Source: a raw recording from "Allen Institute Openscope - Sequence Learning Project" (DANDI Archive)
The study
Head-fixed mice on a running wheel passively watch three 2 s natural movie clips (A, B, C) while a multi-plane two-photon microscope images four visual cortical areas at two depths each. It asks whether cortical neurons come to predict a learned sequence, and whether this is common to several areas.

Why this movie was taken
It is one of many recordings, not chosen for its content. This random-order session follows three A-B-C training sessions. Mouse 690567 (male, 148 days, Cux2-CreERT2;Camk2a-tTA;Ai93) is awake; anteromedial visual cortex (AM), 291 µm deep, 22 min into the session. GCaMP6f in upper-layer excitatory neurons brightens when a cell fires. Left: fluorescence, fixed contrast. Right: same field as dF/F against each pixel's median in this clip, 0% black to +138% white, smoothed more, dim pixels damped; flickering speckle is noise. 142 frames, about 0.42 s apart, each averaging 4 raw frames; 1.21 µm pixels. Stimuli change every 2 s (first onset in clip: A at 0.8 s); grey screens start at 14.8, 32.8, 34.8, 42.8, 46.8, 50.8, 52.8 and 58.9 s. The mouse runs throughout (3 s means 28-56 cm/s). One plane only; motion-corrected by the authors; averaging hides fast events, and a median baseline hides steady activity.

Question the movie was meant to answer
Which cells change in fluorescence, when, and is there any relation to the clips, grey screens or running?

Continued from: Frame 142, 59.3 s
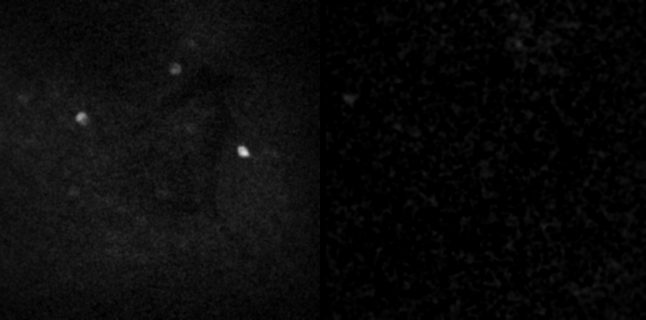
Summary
AM's upper-layer excitatory neurons combine visual input with local recurrent and behavioural signals; GCaMP6f reports their spikes as slow calcium rises. Activity was sparse. One neuron was already bursting at 0.0 s, filling its dendrites; they emptied by 1.7 s, but its soma took until about 8.8 s. A second neuron, the brightest at rest, burst from 32.0 s in clip C, kept its dendrites loaded through grey until about 36 s, fired briefly at 38.3 s, then cleared calcium until about 53.9 s. Other cells fired for about a second or less, and several did so repeatedly at the same point of one clip or just after a clip gave way to grey.

Broad background changes followed each clip's time course, added equal counts to tissue, vessels and dark corners, and recurred in stationary mice. They are probably display light reaching the detector, not brain motion or population activity; somata moved by less than half a micrometre.

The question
Partly answered, and more positively than single events suggest. One edge neuron rose after five of six clip-to-grey changes (15.1, 33.2, 43.3, 47.5, 59.3 s; not after 50.8 s) and hardly otherwise; a partner joined at the first three. Late in clip B, a lower-edge neuron fired in four of six showings (12.2, 18.5, 20.2, 56.4 s), with others joining at 18.1-18.5, 20.2 and 56.4 s. In clip C, one cell fired 1.1-1.2 s in (0.0, 40.0, 45.9, 58.1 s), another 1.5-2.0 s in (clearest at 38.7 and 58.5 s), and a third 0.5-0.7 s in (9.3, 37.4, 39.5 s, once also in A). Responses are unreliable and the showings few, so tuning is likely rather than proven. A training recording of the same field three days earlier gives modest support: three of these cells again favoured the same moment of B or C. Such sparse, timed but unreliable responses are known for natural movies in primary visual cortex [PMC8397750]. The mouse ran throughout, so running cannot be tested here. Sequence prediction cannot be judged.

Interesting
1. Two of the three brightest resting neurons produced huge bursts with tails of many seconds, at different times. Both burst again, with slow tails, in the recording three days earlier, one of them while the mouse stood still, so this is a lasting trait and running is not required. High indicator content could buffer calcium and slow its clearance, or these cells could be unusually excitable or unhealthy. Epileptiform events occurred in one of seven mice of this genotype [PMC5604087], but bursts of single cells are a different pattern. Compare resting brightness with decay across many cells, and patch bright and dim cells.

2. The second burster's rise is a ring at 32.4 s but evenly filled at 43.3 s, although its resting soma is brightest in the middle. Indicator may therefore fill the nucleus, as in cells stressed by GCaMP [PMC9699699], with nuclear calcium rising late and clearing slowly, perhaps engaging activity-dependent genes. I am moderately unsure, since out-of-focus light could fill the middle. Image a nuclear-localised sensor with a cytosolic one.

3. The second neuron kept reloading its dendrites through grey, while the smaller cells fell silent. Dendritic calcium spikes or plateaus could sustain this without a clip. Persistent firing is fairly likely, the mechanism a guess. Faster imaging of soma and dendrites with voltage recording would test it.

